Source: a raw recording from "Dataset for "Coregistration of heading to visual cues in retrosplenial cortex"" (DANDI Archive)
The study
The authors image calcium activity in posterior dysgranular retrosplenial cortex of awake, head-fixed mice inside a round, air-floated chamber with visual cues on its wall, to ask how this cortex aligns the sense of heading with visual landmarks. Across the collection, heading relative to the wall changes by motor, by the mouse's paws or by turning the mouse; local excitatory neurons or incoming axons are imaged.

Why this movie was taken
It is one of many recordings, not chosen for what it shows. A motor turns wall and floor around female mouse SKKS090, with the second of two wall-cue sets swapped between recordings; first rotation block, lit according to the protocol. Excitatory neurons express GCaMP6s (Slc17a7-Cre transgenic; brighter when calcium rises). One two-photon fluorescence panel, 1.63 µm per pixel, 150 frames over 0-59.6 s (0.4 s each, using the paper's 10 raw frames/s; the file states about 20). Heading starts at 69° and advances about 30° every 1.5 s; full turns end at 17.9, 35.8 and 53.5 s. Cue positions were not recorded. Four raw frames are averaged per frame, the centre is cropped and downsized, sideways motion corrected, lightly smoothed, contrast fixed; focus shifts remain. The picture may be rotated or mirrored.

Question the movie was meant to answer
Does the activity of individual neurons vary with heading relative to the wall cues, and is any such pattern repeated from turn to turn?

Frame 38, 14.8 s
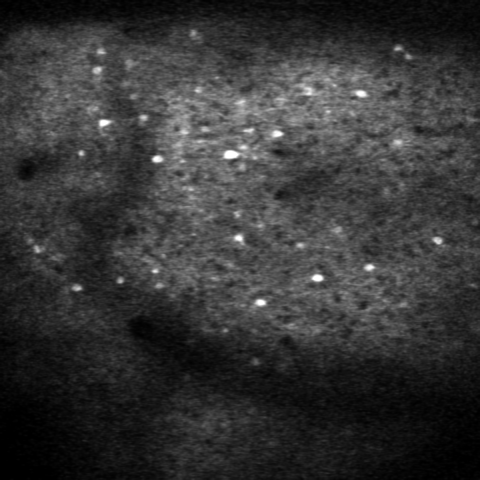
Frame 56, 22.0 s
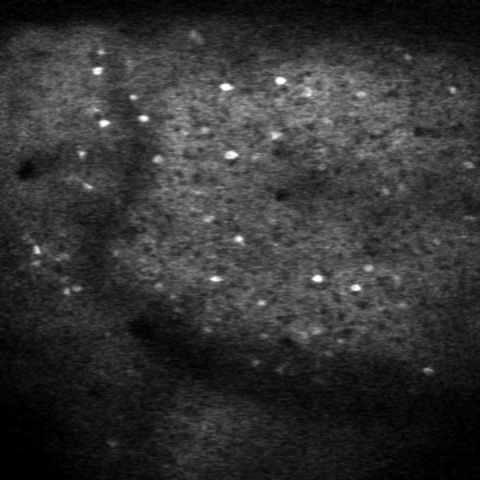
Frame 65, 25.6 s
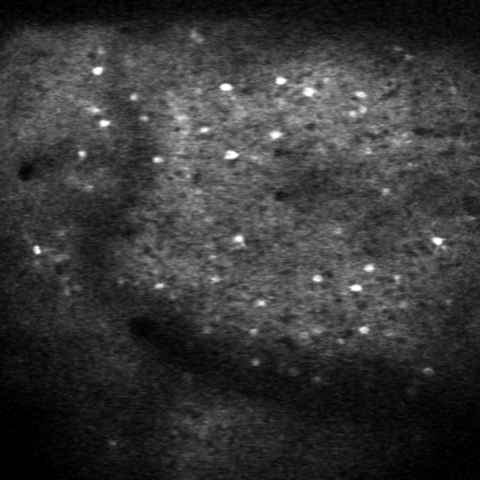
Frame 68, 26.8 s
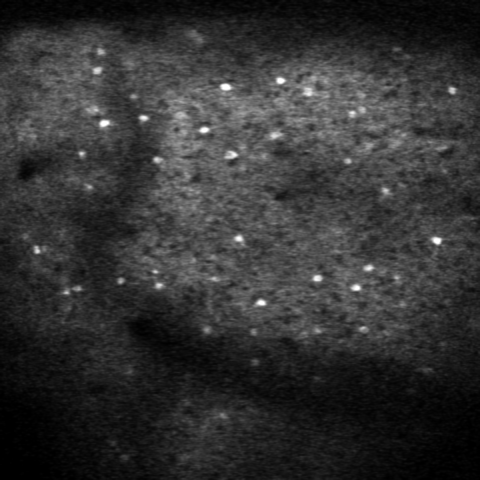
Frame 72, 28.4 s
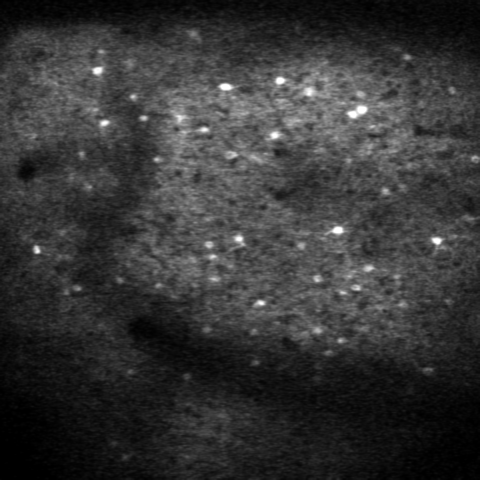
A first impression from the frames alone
The best heading candidate is broad, and its modulation looks deepest on the third turn. Seen: this neuron is bright at 0-2 s, from 14.8 to about 20.4 s, and from 49.2 to 54.4 s. It is weak or absent near 45 s and at 59.6 s. On turn two it is only moderate near 32-34 s, and it is also bright near 25.6 s, well outside the preferred range. After the shared event near 42 s its low point is close to the neuropil and its peak is strong. Inference: the cell may have a broad heading or landmark preference whose gain changes with state, or a response that sharpens with repetition. Three turns cannot separate this from chance or focus.

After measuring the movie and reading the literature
One neuron's heading swing deepens, cause unresolved
In one candidate neuron of one mouse, brightness rises over a similar range of headings on three turns and falls lower between rises on each turn, but three turns cannot show that heading drives it, and the picture itself changes around the third turn.

What cannot be tested comes first: more turns, darkness, the other cue set for this cell, pupil and depth are not in these files, so neither tuning nor cause can be settled.

The observation concerns one spot in one movie over three turns. It is real: brightness is high at 0-2, 14.4-19, 31-35 and 49.2-55 s, at headings of roughly 340° to 110°, low near 46 s and 59.6 s, with an out-of-range burst at 25.6 s. Turn three has the deepest swing. In-range brightness is 129, 116 and 125 on the three turns, while out-of-range brightness is 93, 94 and 60. The floor falls; the peak does not grow, although clipping limits what the raw peak can show.

I first suspected that two overlapping sources created this. The spot does appear to hold two: its centre moves about 1 px in mid-movie, more in x than 15 of 15 comparison cells. But separating them leaves the effect, and makes it clearer: the main source's floor is 126, 79 and 42, falling in 3 of 3 source models and on an almost unclipped edge. Overlap is therefore not the cause.

A plane change is the next candidate. Inactive background texture steps around 42-47 s, in 4 of 4 central regions, and the brightness pattern across 340 spots is much less preserved across that time than earlier (0.43-0.47 against 0.72-0.85). An axial shift is inferred, not measured. It probably touches the lowest values at 43-48 s. Yet the source was already low at 36-42 s, its later peak was not dimmer, and its rise at 49.2 s took one frame. Focus alone is not convincing.

Whether the cell is heading tuned is also open: p=0.03 for the raw spot, 0.08 for the separated source, and it ranks fourth of 340 candidates, of which 27 pass 0.05 against 17 expected. State-dependent gain lacks an ordered peak change. Sharpening by repetition would look like the rising contrast seen here (0.14, 0.24, 0.59), but in four other three-turn movies only 11 of 38 repeatable candidates are deepest on turn three, which is chance; over all candidates three of six movies, including this one, show a slightly greater last turn. The same cell was not found in the mouse's overlapping recording.

The source paper already reports repeating heading-tuned neurons here (14.2%). Population gain is known in thalamus (PMC10060160). What is left is a falling floor in one cell, without a demonstrated cause.

Decisive: unmixed tuning over all blocks, light and dark, against a z-stack and pupil.

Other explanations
(a) Tuned cell with a decaying floor from slow calcium, an early additional active period or adaptation: fits floor 126, 79, 42; about 35%; mechanism untested.
(b) Plane or tissue change lowering the floor: about 30% as main cause; evidence both ways above.
(c) Untuned cell with chance slow bursts: bursts at 11, 25.6 and 31 s. Turn-to-turn correlation ROI 0.585, p=0.0275; A alone 0.49, p=0.08 (against tuning); rank 4 of 340 screened with p=0.02, when 27 of 340 have p<0.05 and 17 are expected; does not survive correction. About 30-50% for the heading part.
(d) State-dependent gain: would be expected to scale the peak. A at peaks is 192 (0-2 s), 161, 134, 212: no ordered growth, but fluctuation with state cannot be excluded without pupil. About 10%.
(e) Sharpening by repetition: A's contrast index rises 0.14, 0.24, 0.59, which is what sharpening would look like (for); three turns, one cell, 11 of 38 elsewhere (against). About 10%.
(f) Overlap alone: against, since unmixing makes the deepening clearer. About 5%.
(g) Neuropil/illumination: rejected, ring stays about 61-78.

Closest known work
Nearest: PMC10082791 (opened, passages): same dataset and preparation; repeating heading-tuned retrosplenial neurons. Left over: only the falling floor over three turns in one candidate cell.
PMC10060160 (opened, passages): population network gain in thalamic head-direction cells changes with cue conflict, reset and darkness; differs in area, population measure and moved cues.
PMC8823706 (abstract only in search): visual input raises gain of angular head velocity tuning in retrosplenial cortex; different variable.
PMC7064342 (abstract only in search): landmark coding in retrosplenial cortex more robust after task learning; much longer time scale.
PMC7318612 (abstract only in search): axial motion artefacts in two-photon imaging.

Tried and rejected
Own first explanation (overlap plus refocusing accounts for most): overlap part contradicted by unmixing, refocusing part not decisive.
Ring subtraction, NMF (cross-talk), two- and three-source fits. B partly copies A at peaks, so unmixing is imperfect.
Lateral shift: mostly below 0.6 px, one patch 0.8 px at 44 s.
Population screen p<0.05: main 27/340, others 15/141, 14/130, 28/112, 8/118, 16/137. Measurements that go against 'no deepening elsewhere': over all candidates, median depth is slightly greatest on the last turn in main (16.3, 14.6, 17.3), rec_16005729 (39.1, 35.9, 40.9) and rec_16005649 (turn 7: 22.0, turn 4: 21.4).
Could processing produce it? Four-frame averaging and smoothing blur neighbours and onsets but cannot create a slow floor change; rigid correction leaves focus shifts, which could; fixed contrast clips peaks and could hide peak growth in the ROI (the fit drops clipped pixels), not lower the floor. The clip is 600 of 7,550 raw frames, so three turns are an accident of excerpting, and the cell was picked as the best looking.

